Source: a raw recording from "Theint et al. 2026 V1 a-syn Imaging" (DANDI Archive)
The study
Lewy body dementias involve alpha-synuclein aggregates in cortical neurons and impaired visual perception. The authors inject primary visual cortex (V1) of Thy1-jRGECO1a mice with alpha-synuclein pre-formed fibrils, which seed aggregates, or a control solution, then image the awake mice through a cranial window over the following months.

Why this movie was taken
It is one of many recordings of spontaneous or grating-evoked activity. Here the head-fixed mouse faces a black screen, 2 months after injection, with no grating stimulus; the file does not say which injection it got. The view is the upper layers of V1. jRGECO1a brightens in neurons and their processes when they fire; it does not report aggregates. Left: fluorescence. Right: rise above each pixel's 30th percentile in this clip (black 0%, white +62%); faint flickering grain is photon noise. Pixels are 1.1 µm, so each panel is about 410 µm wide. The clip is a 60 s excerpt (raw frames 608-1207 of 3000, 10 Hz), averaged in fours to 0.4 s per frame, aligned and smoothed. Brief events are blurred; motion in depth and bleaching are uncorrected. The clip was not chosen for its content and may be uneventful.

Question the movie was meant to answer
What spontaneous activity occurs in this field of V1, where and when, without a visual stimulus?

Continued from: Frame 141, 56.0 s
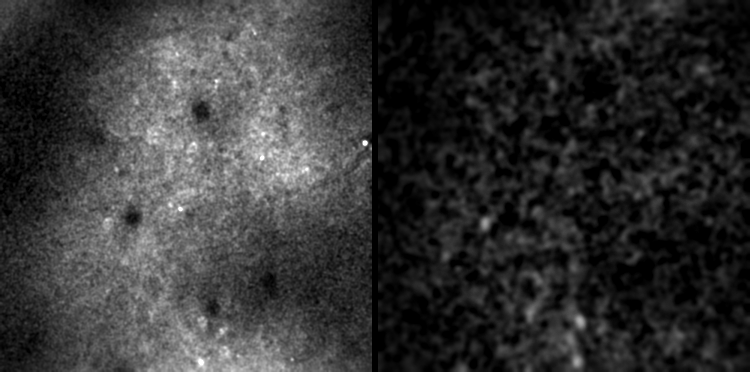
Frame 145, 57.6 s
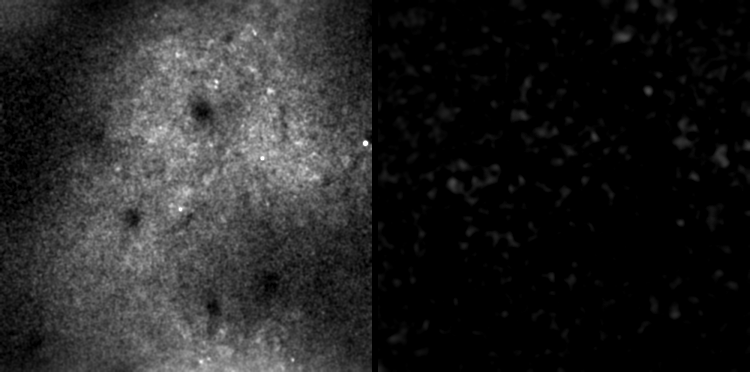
V1 rises as a whole, moves its firing from the lower field to the top and then around the upper vessel, and then drops to baseline everywhere. At 56.4 s neuropil is 6-10% up in all parts of the field. Two top sites about 25 µm apart, a ring-shaped soma and a lower-field body are active with it. The ring fits calcium in cytoplasm around a nucleus that excludes the sensor. The fine puncta are at full brightness, so shared synaptic drive is a better explanation than motion. By 56.8 s the ring and the lower body are silent, while one top site persists and neuropil stays raised, most in the upper field.

By 57.2 s the top site has faded and several compact sites rise within about 60 µm of the upper vessel. They could be a briefly co-recruited group, but sharper processes and puncta appear with them, so some may have drifted into the plane.

At 57.6 s almost all of them vanish together and the neuropil falls 3-6% below its usual level, leaving one weak site farther out. A new dark slit, probably a capillary, near the central punctum indicates a small depth shift, which may have hidden some weak bodies. The established puncta and vessels are unchanged, though, so most of the field-wide fall is probably a loss of shared drive.

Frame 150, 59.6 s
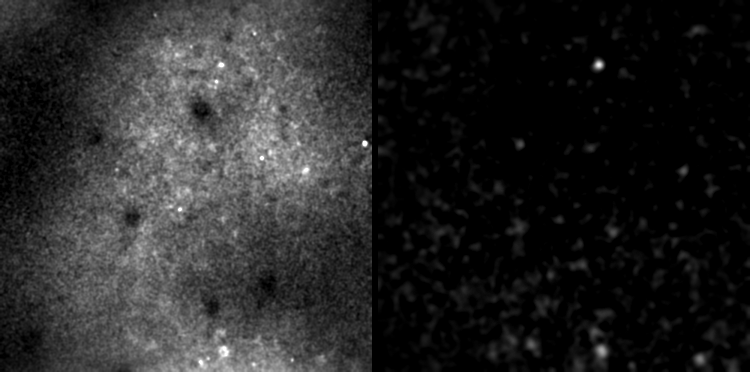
V1 sinks once more and then climbs out of its low, again passing firing between single neurons. After a slight recovery at 58.0 s, the neuropil is about 5% down everywhere at 58.4 s with the fine puncta unchanged, so shared drive has probably been withdrawn again. An upper-field soma turns on faintly in that frame, becomes intense at 58.8 s and is gone by 59.2 s, as expected of a short burst followed by calcium clearance. A site about 20 µm away had been active at 57.2 s and was fading through 58.0 s, so neighbours probably took turns.

The neuropil lifts broadly at 58.8 s while the main vessels stay well defined. Returning shared synaptic drive is plausible, but ring outlines sharpen and a small dark gap emerges, so a small depth shift may add weak sites.

At 59.2 s one cell beside the second vessel and another about 105 µm away rise modestly, then fade. By 59.6 s the repeat-firing top site and a bottom soma dominate, with weaker lower companions. A bright body in the bright patch rises only modestly, so its brightness alone does not show strong firing.

The clip ends as it began, with sparse, staggered somatic firing, set on neuropil that has repeatedly risen and fallen across the whole field.

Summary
Excitatory neurons in upper V1 turn spikes into calcium entry through voltage-gated channels, and jRGECO1a reports that calcium. Without a stimulus, firing here probably reflects recurrent input and behavioural state. Two kinds of activity run together. Somata worked as a sparse, shifting relay: one strong cell opened the clip (0.0 s), and small groups followed at 5.6-6.0, 10.0, 16.8, 19.6-20.8, 33.6 and 38.4-38.8 s. The broadest recruitment came at 47.6-48.0 s and narrowed by 48.4 s. Single-cell firing returned by 58.4-59.6 s. Beneath this, neuropil rose and fell across the whole field, with sharp lows at 14.4, 28.4, 32.8, 40.4, 46.8, 52.4-53.6 and 57.6-58.4 s and highs including 19.6-20.0, 47.6-48.0 and 56.4 s.

Most somatic transients lasted 0.4-1.2 s. The sensor halves in under 0.2 s in published lines of this mouse [PMC6181368], so those spanning several frames probably reflect continued firing. Several cells returned repeatedly.

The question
The movie largely answers this. Somatic activity is sparse, brief and staggered, scattered over the field, including the vessel surroundings, upper field and bottom edge. It is not independent of the background: about two soma-sized sites were active in the low frames, six in ordinary frames and ten in the high ones. Neuropil moved together in all four quarters of the field. Fine puncta kept their brightness through most of these swings, so depth motion or lost illumination is an unlikely cause. Shared drive is the best reading, in line with neuropil coherence over at least 200 µm in mouse V1 [PMC5519560].

Limits remain. Puncta dimmed about 10% at 20.8, 32.8-33.2 and 56.0 s, so motion may contribute there, and small depth shifts may add weak sites elsewhere. The rise map sets its own baseline, so steady firing would be hidden, and signal slipped about 5% over the clip. Frames of 0.4 s cannot order spikes. The movie cannot reveal any fibril effect.

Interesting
Two bottom neurons about 20 µm apart fired at different times: one at 10.0-10.8 and 47.6 s, the other at 30.4 and 59.6 s, never both strongly in one frame. Another bottom pair, a different one, rose together at 17.6 s. Closeness alone therefore does not set coincidence. Confidence is moderate; the full session would test whether either pattern exceeds chance.

A curved process about 60 µm long lit up at 47.6 s between a top soma and a site that had fired one frame earlier. Both ends fired together at 54.4 s without a visible process, and the second end often fired alone. Back-propagating spikes in a dendrite are possible, but its owner is unknown. Confidence is low; volumetric imaging or sparse labelling would trace it.

The neuropil lows could be brief withdrawals of shared synaptic drive, some lasting a single 0.4 s frame. Arousal is one candidate, since it shifts membrane potential in awake V1 [PMC5883328], but nothing here reports behaviour. Confidence is moderate that the lows are real and low on their cause; pupil and running records, plus a calcium-insensitive second channel, would separate state from motion.

